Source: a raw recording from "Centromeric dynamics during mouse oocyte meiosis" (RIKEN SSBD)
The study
The collection holds confocal time-lapses of mouse oocytes in meiosis, covering SUMO, PIAS ligases, Sgo2 and PP2A at centromeres, and centromeric cohesion.

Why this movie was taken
It is one of several recordings of oocytes expressing mEGFP-tagged PIAS1, PIAS2, PIAS3 or PIAS4, apparently made to compare where these proteins localise. No drug or other treatment is stated. Left panel: fluorescence, a maximum projection of 17 planes 1.5 µm apart; green is mEGFP-PIAS1, magenta is not named and is probably H2B-mCherry (chromosomes). Right panel: transmitted light, middle plane only. Scale 0.128 µm per pixel, field 33 µm. There are 218 frames about 2.99 min apart, 0 to 649.8 min from the start of recording; the meiotic stage at the first frame is not recorded. 118 frames are missing and black, so events may fall in gaps. Whole-field jumps are probably the microscope re-centring on the chromosomes. Images are smoothed, gamma 0.8, with one fixed contrast per channel; bleaching is uncorrected, and the projection hides depth.
Question the movie was meant to answer (inferred): where is mEGFP-PIAS1 in the oocyte relative to the magenta signal, and does its distribution or intensity change over the recording?

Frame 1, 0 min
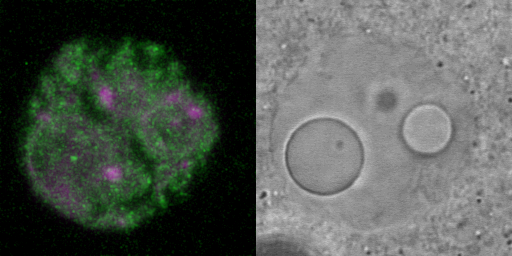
The oocyte is still in prophase I, with its germinal vesicle (nucleus) intact; whether the arrest has already been released cannot be seen. Transmitted light shows a smooth nucleoplasm about 25 µm wide, set in granular cytoplasm and holding two sharply outlined nucleolus-like bodies. A third, darker one probably lies out of focus.

PIAS1 is a SUMO E3 ligase, which helps attach the small protein SUMO to target proteins. In other work, SUMO pathway proteins act on chromatin, and in oocytes they influence chromosome congression and centromeric cohesion. Here mEGFP-PIAS1 is almost entirely nuclear, spread through the germinal vesicle as a fine-grained signal with patchy gaps and one brighter speck, while the cytoplasm is near background. That fits active nuclear import. It is moderately stronger where the chromatin marker is stronger, so part of it is probably chromatin-associated.

The magenta marker, probably H2B, forms a few compact clumps in a faint haze, as expected of mostly decondensed chromatin with some heterochromatin, perhaps clustered centromeric regions. PIAS1 is not enriched on these clumps compared with their surroundings, though the projection could hide local detail.

When meiosis resumes, CDK1 activity normally drives envelope breakdown, chromosome condensation and spindle assembly. The test is whether PIAS1 then disperses into the cytoplasm or stays with chromosomes, perhaps at centromeres. Because the tagged protein is expressed exogenously, its level may differ from endogenous PIAS1.

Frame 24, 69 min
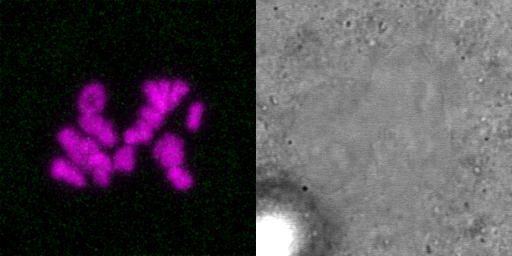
The oocyte has resumed meiosis. At 27 min the germinal vesicle and nucleolus-like bodies are still there; by 36 min both are gone, so envelope breakdown falls within those 9 minutes, presumably driven by CDK1. Chromatin then condenses from a tangled mass at 36 min into compact bivalents by 69 min, one visibly ring-shaped, as expected of homologues held by crossovers and arm cohesion. They are not yet aligned, which fits prometaphase I.

PIAS1 leaves in two steps. At 24–27 min it resolves into strands with empty gaps inside the intact nucleus, increasingly matching the condensing chromatin. At 36 min, with the nucleus open, the unbound pool is gone, but a clear signal still coats the chromatin, roughly 60% as bright there as at the start. By 51 min this too is at background, and bivalents at 69 min show no centromeric enrichment. So the free pool probably disperses at breakdown, and the chromatin-bound pool comes off within the next 15 minutes as chromosomes condense. Release into the far larger cytoplasm could dilute it below detection. Degradation, or bleaching, cannot be excluded.

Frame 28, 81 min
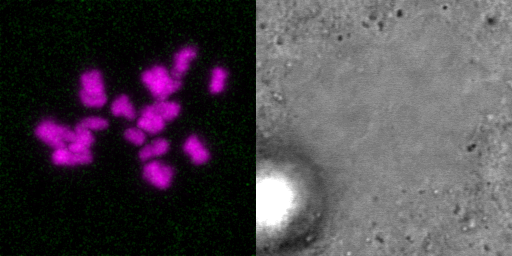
The bivalents are moving apart as prometaphase I proceeds. At 69 min they lay in touching chains. Now many stand alone with clear space between them, and the group has spread from roughly 20 by 14 µm to 25 by 19 µm, although one cluster still overlaps. Some of this could be the set rotating within the projection, but spreading along both axes favours real dispersal. In other mouse oocyte work, microtubules growing from many acentriolar organising centres form a ball and push bivalents outward before they gather at its equator. That is probably starting here, though the spindle is unlabelled. The bivalents lie within a granule-poor zone, seen in transmitted light, which probably marks the former nuclear region and the forming spindle.

mEGFP-PIAS1 remains at background, with no repeated signal on bivalents or at their ends. One isolated speck beside a bivalent is no evidence of centromeric binding. Resolving the bivalents has revealed no hidden PIAS1 pool, but a small one could lie below detection.

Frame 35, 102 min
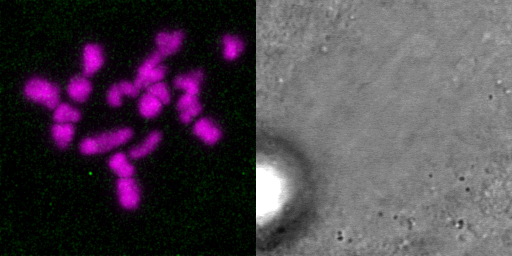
The bivalents keep dispersing through prometaphase I. The group widens from about 25 by 19 µm to 29 by 23 µm; its long axis reaches nearly full length by about 90 min, while its short axis still grows. The cluster that still overlapped at 81 min loosens more slowly. A rod-like bivalent with one brighter end is still touching it at 93 min and stands alone by 102, so the cluster comes apart between those times, when no frames exist. The bivalents also change neighbours and orientation in different ways, so rotation of the whole set cannot explain the spreading. The growing microtubule ball, still unlabelled, is probably pushing and sliding them outward.

A chromosome-poor space has opened inside the group. In other mouse oocyte work, bivalents form a belt around the spindle before aligning. This could be its beginning, but several bivalents remain central in projection and no metaphase plate has formed.

mEGFP-PIAS1 stays at background. Its rare specks do not recur on the same bivalent, and the brightest now lies away from chromatin, again giving no evidence of centromeric binding.

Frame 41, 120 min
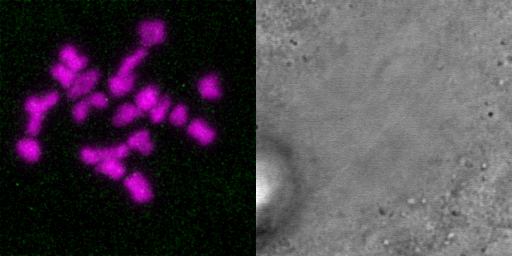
The bivalents have stopped spreading as a group and are now mainly being repositioned within prometaphase I. The group spans about 27 by 24 µm, against 29 by 23 µm before. The outlying bivalent approaches its nearest neighbour, from roughly 11 to 6 µm, about half of this after 114 min. Another, on the opposite flank, separates from its partner and moves outward. Such opposing movements suggest forces acting on individual bivalents rather than uniform expansion. Probably microtubules push on arms while lateral kinetochore contacts or motors pull, but neither spindle nor kinetochores are labelled.

Bivalents also turn: one slender rod near the chromosome-poor space becomes compact, probably by tilting toward the optical axis. That space persists, compatible with an early belt, but central bivalents remain and no plate exists.

mEGFP-PIAS1 stays at background. Two adjacent specks on one bivalent at 111 min are gone by 114, and a speck at another's end at 120 min is new, so neither indicates stable centromeric binding.

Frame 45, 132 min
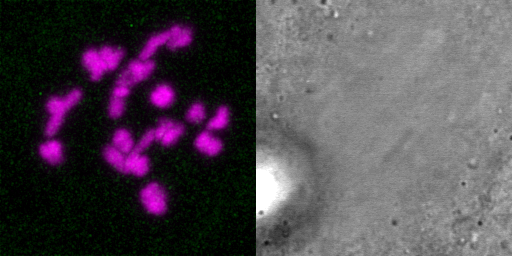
Prometaphase I bivalents are trading neighbours while the group stays about the same size, now roughly 25 by 25 µm. The outlying bivalent still closes steadily on its neighbour, from about 6 to 3.5 µm. On the opposite side, a dimmer bivalent leaves its cluster and joins a curved file, while two central bivalents leave a round one isolated and probably move toward the lower cluster. These contacts were exchanged mostly between 120 and 129 min, when no frames exist; projection may exaggerate some.

The file and the wider clearing inside the group could be early belt formation by unlabelled spindle microtubules. However, a thin streak in transmitted light matches a rod-shaped bivalent near the group's centre, in position and tilt. That bivalent therefore probably lies near mid-depth, inside the group, and arguably the belt is incomplete. No plate exists.

mEGFP-PIAS1 remains at background; its clearest specks now lie off chromatin, and none marks the same bivalent repeatedly.

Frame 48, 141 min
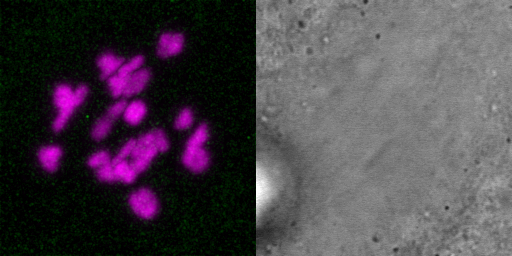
The oocyte is still in prometaphase I, but its elongated bivalents now point the same way, which is probably the first sign of a spindle axis. At 132 min the rods curved or tilted differently. By 141 min those in the upper cluster, the dim central rod and the thickened lower cluster lie nearly parallel, and faint transmitted-light streaks share that tilt. Growing bipolarity, with opposing pulls on homologous kinetochores, could cause this. Several compact bivalents show no clear axis, perhaps because they are seen end-on, so orientation is incomplete.

Exchange continues: the curved file breaks up as its end bivalent separates, mostly after 138 min, so it was not a stable belt segment. The isolated round bivalent instead approaches the dim rod, from about 6 to 3.5 µm. The outlying bivalent now touches its neighbour in projection. The group narrows slightly, to about 22 by 24 µm, without forming a plate.

mEGFP-PIAS1 remains at background, its brightest speck off chromatin.

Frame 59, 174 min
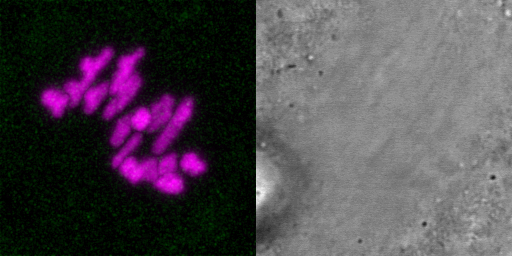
The oocyte's bivalents are now congressing: they gather along the axis shared by their rods and form a broad, oblique band, a loose forerunner of the metaphase I plate. Along that axis the group shrinks from about 24 to 14 µm, mostly after 156 min, in a gap without frames; across it, it stays near 22 µm. The rods lie along the shrinking axis yet do not shorten consistently, so rotation in the projection is a poor explanation.

This supports the spindle-axis reading at 141 min. Opposed pulling on homologous kinetochores probably keeps the bivalents stretched, while motors and microtubules move outliers toward the equator; one isolated bivalent had joined a rod by 153 min. Transmitted-light streaks still run parallel to the rods.

Alignment is incomplete. The band is staggered, and compact bivalents along one end show no clear axis, so they may be end-on or not yet bioriented.

mEGFP-PIAS1 remains at background, with no recurrent centromeric signal as alignment proceeds.

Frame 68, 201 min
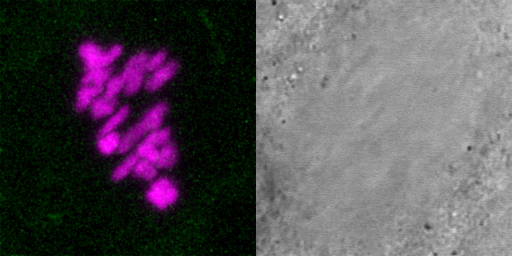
The oocyte's bivalents keep their shared orientation, but congression has stalled short of a metaphase plate. The stagger in the band largely straightens by 186 min. By 201 min a gap has opened between its two halves, and the band spans about 16 µm along the rods' axis, against 14 µm before, and still about 22 µm across it. Bivalents probably still oscillate and correct their microtubule attachments. Two compact bivalents at one end become one larger bright mass by 198 min, perhaps through overlap in projection. In transmitted light, granule-rich cytoplasm flanks a clear zone elongated along the rods, supporting a bipolar spindle.

mEGFP-PIAS1 shows very faint patches on opposite sides of the bivalents, each roughly 15–16 µm away and close to the rods' axis. One is hinted at from 174 min; its opposite partner is clear at 198 and 201 min, and both are more persistent than the earlier specks. They probably mark spindle poles: SUMO-1 has been reported on spindles in meiotic cells (PMC4616058), and a sibling oocyte expressing mEGFP-PIAS1 shows a similar patch on one side of its aligned bivalents. Without a pole marker, this stays an inference. Centromeres still show no enrichment.

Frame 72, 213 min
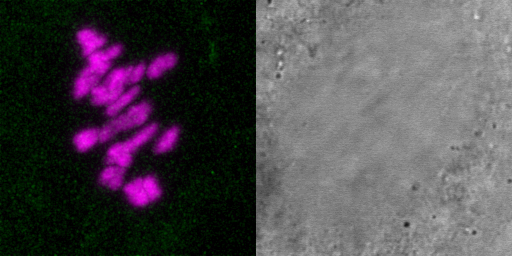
The oocyte is still in prometaphase I, and individual bivalents are being pulled off the loose equator toward opposite spindle ends. A bright, compact bivalent leaves the slender rod beside it (about 3 to 7 µm), while another detaches from the lower cluster on the opposite flank, mostly before 207 min; the two move from about 7.5 to 10.5 µm apart. Most other rods keep the shared axis, so these look like local excursions, probably as kinetochores lose or correct attachments and one pole's pull briefly wins.

The long central rod shows a break at 207 min but is continuous again by 213 min, so this is not homologue separation; two bivalents overlapping end to end is likelier. The large bright mass now shows a cleft, supporting overlap of two bivalents.

A faint mEGFP-PIAS1 patch stays near one presumed pole. Its opposite partner is visible at 207 min but unclear by 213 min, so two-pole labelling remains tentative. Centromeres still show no enrichment.

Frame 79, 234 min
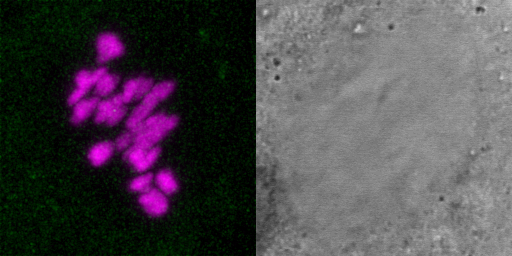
The oocyte's excursions toward the spindle ends prove partly reversible: two displaced bivalents return to the loose equator while one stays out. The bivalent that had left the lower cluster approaches by 222 min and touches it by 228. Another at the upper flank first stays far out, stretching the group to about 19 µm along the rods' axis at 216–228 min, then rejoins between 228 and 234 min, apparently overlapping a rod end to end. The group therefore shortens to about 14–15 µm, although the compact bivalent on the opposite side remains off the equator. Opposing kinetochore pulls and motor-driven congression probably restore position as attachments are corrected.

The large bright mass separates into two bodies by 228 min, confirming overlap, and the long central rod breaks again at 216 and 228 min, favouring two bivalents. A round bivalent drifts away from one end of the band, so no compact plate exists.

Faint mEGFP-PIAS1 patches persist on one side, about 13–16 µm from the bivalents and near the rods' axis, sometimes as two neighbouring spots. On the opposite side only a weak trace appears at 234 min, so one presumed pole is supported and the other remains uncertain. A single new speck on one bivalent is no evidence of centromeric enrichment.

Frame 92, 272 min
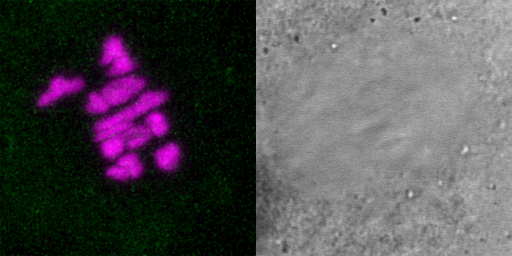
The oocyte has resumed congression: most bivalents now lie side by side in a tighter equatorial band, although prometaphase I is not over. Across the spindle axis, the group shortens in steps, from about 22 µm at 240 min to 20 at 255 and 19 at 264, as bivalents at its ends draw inward; the main stack is about 10 to 11 µm deep along the axis. The compact bivalent left off the equator closes on the band by 255 min and has joined it by 264. As it returns, an elongated one from the opposite flank moves out by 255 min and is still about 7 µm from its nearest neighbour, toward one pole, at 272. So attachment correction probably continues, one bivalent at a time.

The rods' shared axis has turned by roughly 15°, mostly between 240 and 264 min, and the transmitted-light streaks have turned with it. The spindle has therefore probably rotated as a unit.

mEGFP-PIAS1 remains undetected at centromeres; the earlier speck vanished by 240 min. The faint patches on one side turn with the rods and keep about 13–15 µm from the bivalents, as expected if they belong to a spindle pole; they dwindle to one by 272 min. A counterpart opposite is at most marginal.

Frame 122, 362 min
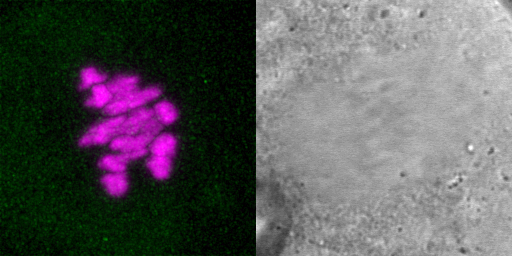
The oocyte has gathered all its resolvable bivalents into one staggered equatorial band, approaching metaphase I. The elongated straggler still projects at 290 min and has joined by 308, so the group shortens along the spindle axis from about 15 to 12 µm, then stays at 12–14 µm through 362 min. Across the axis it stays near 17 µm. Rods remain parallel, consistent with tension between paired kinetochores, but compact bivalents still sit at the band's edges and a gap opens beside two of them by 362 min. The plate is therefore loose, and no homologues have separated. Local repositioning probably continues beneath this stable overall size.

What is probably the oocyte's edge enters the field by 308 min, about 22 µm from the chromosomes, near the spindle's direction. Actin-driven migration toward the cortex is known from other work, but this shift is too small to establish it.

mEGFP-PIAS1 shows no centromeric enrichment. The axial patch fades after 272 min, so it was lost, moved out of the imaged depth or sank into a rising background. Diffuse signal outside the chromosomes climbs slowly and falls off toward the presumed edge, so it comes from cytoplasm; continued production of tagged PIAS1 could explain it, though autofluorescence and changing image brightness may contribute.

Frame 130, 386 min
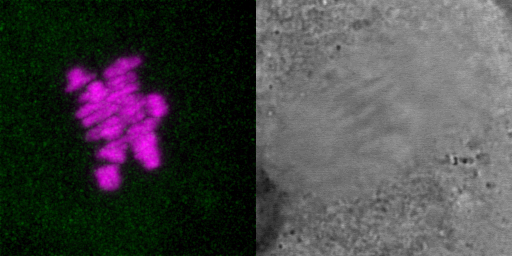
The oocyte is refining its alignment near metaphase I: the central bivalents pack into a more regular, side-by-side stack, but some at the margins still wander. The gap that split the central rods at 365 min has closed by 377 min. A rod still protruding toward one pole at 377 min is drawn level with its neighbours by 386 min. A round bivalent on the opposite side pulls clear by 377 min, then touches the stack again by 386 min, probably as opposing kinetochore pulls rebalance. Compact bivalents still lie to either side of the equator, so the whole group stays about 13 by 17–18 µm and the plate remains incomplete.

The rods turn by roughly 10°, as do the transmitted-light streaks, while the outer bivalents turn less. The spindle axis is probably shifting slightly. The presumed cell edge remains about 22 µm away, so no cortical migration is evident.

mEGFP-PIAS1 still shows no centromeric or convincing polar enrichment; tighter alignment is not accompanied by detectable recruitment.

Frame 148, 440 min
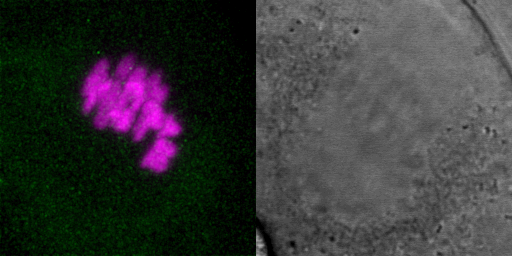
The oocyte has probably begun moving its metaphase I spindle toward the cortex. The bivalents lie about 22 µm from the presumed cell edge at 386 min, 19 µm at 422, 17 at 431 and 16 at 440, while moving away from a round, highly refractile inclusion on the opposite side, probably an oil droplet left by microinjection. Camera re-centring cannot produce that approach, although a change of focal plane could contribute. In other mouse oocytes, F-actin and myosin drive such migration; neither is labelled here.

The rods' axis turns by about 30°, mostly before 422 min, and transmitted-light streaks turn similarly. The spindle therefore probably rotates as a unit, remaining oblique to the edge.

A round bivalent still apart at 422 min touches its neighbour by 431, and the pair merges in projection by 440. The band tightens slightly but stays staggered. Its internal gaps are not homologue separation, since no two sets part.

mEGFP-PIAS1 specks on bivalents at 431 and 440 min differ in position, so centromeric enrichment remains unsupported. Faint diffuse signal fades toward the edge, fitting cytoplasmic PIAS1 or autofluorescence.

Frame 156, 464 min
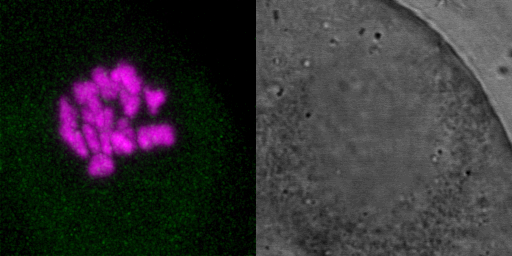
The oocyte's metaphase I spindle is probably tipping toward the viewing axis, so the bivalent band is now seen partly face-on rather than edge-on. Through 452 min the bivalents stay packed with long parallel rods. By 461 min the group is rounder, about 15 by 15 µm, with an internal clearing, and many bivalents look shorter. Transmitted-light streaks give way to a mottled, rounded clear zone, as expected of a spindle viewed more end-on. The remaining rods' axis has swung by roughly 45°, but the pair at one flank points differently, so some loss of alignment or attachment correction cannot be excluded. Two homologue sets have not separated, so this is not anaphase.

The bivalents' centre is now about 13 µm from the nearest cell edge, against 16 µm, supporting cortical migration. However, the edge's changed slope suggests the oocyte also rolled or the focal plane shifted.

Diffuse mEGFP-channel signal falls off toward that edge, so it probably comes from cytoplasm, as dilute PIAS1 or autofluorescence. On the bivalents, absent until 452 min, very faint small PIAS1 spots emerge at 461 and 464 min, just above what the cytoplasm shows by chance. This may be the start of recruitment to chromosomes, before homologues part. Two sibling oocytes support it: their PIAS1 also begins to rise on intact bivalents. The spots are too weak to place at centromeres.

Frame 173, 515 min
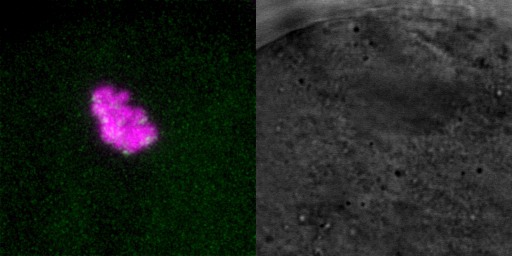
The oocyte has entered anaphase I, about 7.3 hours after envelope breakdown. At 464 min it still held thick bivalents; the marker is dimmer and the bodies thinner at 470, and by 473 min roughly twice as many smaller bodies spread over about 19 by 15 µm. APC/C and separase have probably cleaved arm cohesin, freeing homologues whose sister chromatids stay joined at protected centromeres. The two sets overlap in projection, fitting the tipped spindle inferred earlier.

By 515 min the chromosomes form one compact mass, about 10 by 6–7 µm, probably the set kept by the egg. The other is probably in a polar body outside the imaged volume, although overlap along the viewing axis is possible. An oblique line beneath the cortex may be a division boundary, but extrusion fell in the unrecorded gap.

mEGFP-PIAS1 is being recruited to chromosomes across this division. Its faint spots become more numerous from 464 to 473 min while the chromatin marker dims, so bleed-through cannot explain them; by 515 min the chromatin carries many clear patches, several at its margin. In two sibling oocytes PIAS1 appears on aligned bivalents before they separate, and in one its foci sit at chromosome ends in both departing sets. A drop in CDK1 at anaphase is therefore unlikely to be the only trigger, although it may speed binding. Centromeric identity here remains unproven.

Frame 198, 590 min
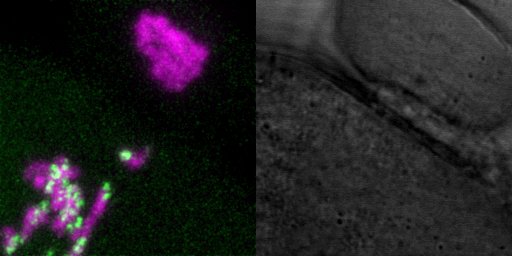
The oocyte has completed meiosis I and individualised its retained chromosomes, probably entering prometaphase II. A smooth polar body lies across a double boundary and holds a separate chromatin mass about 11 by 7 µm, first entering the field at 566 min and confirming where the other homologue set went. The egg's compact mass bends into a thin arc about 12 µm long by 548 min, loosens to about 15 µm by 563–566, then breaks into scattered clumps extending beyond the field by 590. One chromosome lies apart beneath the cortex; no metaphase II plate is seen.

mEGFP-PIAS1 on the egg chromosomes roughly doubles in mean brightness from 515 to 548 min, peaking while they are most compact, and then resolves into bright, often paired foci as they spread. Mouse centromeres sit near chromosome ends, so the paired and end-located foci probably mark sister centromeres, though no kinetochore marker proves it. A long rod with foci at both ends could be two chromosomes end to end or an unresolved bivalent.

Polar-body chromatin lacks these foci, with only a faint diffuse signal above its dim cytoplasm. In a sibling oocyte both homologue sets carry foci when they separate, yet the polar body has none later. Foci are therefore probably lost in the polar body or kept only in the egg, rather than never formed there.

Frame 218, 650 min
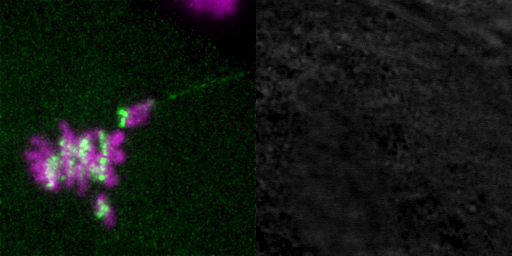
The egg's chromosomes are gathering in prometaphase II, without reaching a clean metaphase II plate. The scattered clumps of 590 min are already clustered at 611, and by 650 they form a mass about 13 by 9 µm, with two chromosomes outside it. A granule-poor zone around the mass probably marks the unlabelled spindle.

mEGFP-PIAS1 foci persist for the whole hour, so PIAS1 stays associated with these chromosomes, whether or not individual molecules exchange. Within the mass they lie mainly inside, one row about 6 µm long, while arms project outward. The outlier nearer the polar body carries joined paired foci at one end, strengthening the sister-centromere reading. Polar-body chromatin still shows none where visible.

A faint PIAS1-channel thread extends from the distal side of the chromosomes toward the cortex. A short segment is visible at 614 min, it is clearer at 626, drops out in some frames, and at 644–650 runs about 10 µm from that outlier's distal tip, where a small PIAS1 spot sits. Because it moves in and out of the imaged depth, these lengths do not show growth. It lacks the chromatin marker, so an ultrafine DNA tether or microtubule bundle is possible, though unproven.

Overall, PIAS1 is nuclear before envelope breakdown, undetected on bivalents through most of meiosis I, faintly present as homologues separate, then apparently centromeric afterward.

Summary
At 0 min the oocyte is in prophase I with its nucleus intact and mEGFP-PIAS1 concentrated there. The nuclear envelope breaks down between 27 and 36 min. The unbound PIAS1 disperses, a chromatin-bound part is still clear at 36 min, and both are at background by 51 min, probably through dilution, although degradation is possible. Chromatin condenses into bivalents that disperse until about 102 min, then trade neighbours. They share an axis by 141 min and form a loose band by 174 min, as expected when a spindle, unlabelled here, becomes bipolar and pulls homologues in opposite directions. Some leave the equator and return (201–234 min), another leaves by 255, so alignment is prolonged; a staggered band forms by 308 min. The spindle probably nears the cortex from 386 min, then tips. Homologues separate between 464 and 473 min, most likely after separase cleaves arm cohesin. One set enters a polar body, seen clearly at 590 min. PIAS1 begins to return to chromosomes around this division, strengthens to 548 min, and forms bright foci that persist to 650 min while the egg's chromosomes gather in prometaphase II.

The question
The movie answers this partly. PIAS1 localisation clearly changes: nuclear at 0–27 min, still on chromatin at 36, undetected on bivalents from 51 to 452 min, very faint spots at 461–473 min, clear patches at 515 min and a peak at 548, then distinct foci to 650 min. Foci are often paired and lie at chromosome ends, best seen on the outlying chromosomes at 590 and 650 min. This suggests sister centromeres, but no kinetochore marker proves it. The first spots are near the detection limit, but two sibling oocytes also gain PIAS1 on intact bivalents before anaphase, one of them roughly 100 min ahead. Recruitment therefore probably starts in late metaphase I. The steep rise falls mostly in the unrecorded gap from 473 to 515 min. Faint patches, mainly on one side of the bivalents at 174–272 min, lie near and turn with the spindle axis, and may mark a pole. Cytoplasmic signal is also higher at 650 than at 132 min, so continued expression may contribute. Bleaching and few oocytes limit measurement.

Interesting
1. The egg's chromosomes carry PIAS1 foci, but visible polar-body chromatin does not. In a sibling oocyte both separating sets carry foci, so the polar body probably loses them. I am fairly sure of the difference, less of its cause, since polar-body cytoplasm is also dimmer. Test by imaging both sets fully with a centromere marker, SUMO staining and measured PIAS1 levels.

2. A PIAS1-channel thread runs toward the cortex from the distal side of the egg's chromosomes, visible by 614 min and about 10 µm long from one outlying chromosome's tip at 650 min, without chromatin marker. It could be an ultrafine DNA tether left from anaphase I, or a microtubule bundle. The thread is clear; its identity is a guess. Test with PICH, DNA and tubulin labels, and topoisomerase II inhibition.

3. PIAS1 resolves into strands at 24–27 min, while the nucleus is still intact, and tracks chromatin more closely; part stays on chromatin until after breakdown. A bound pool may therefore be removed separately from the free one. I am moderately sure, with few frames, though sibling oocytes show similar strands. Test with dense imaging, photobleaching recovery and CDK1 inhibition.

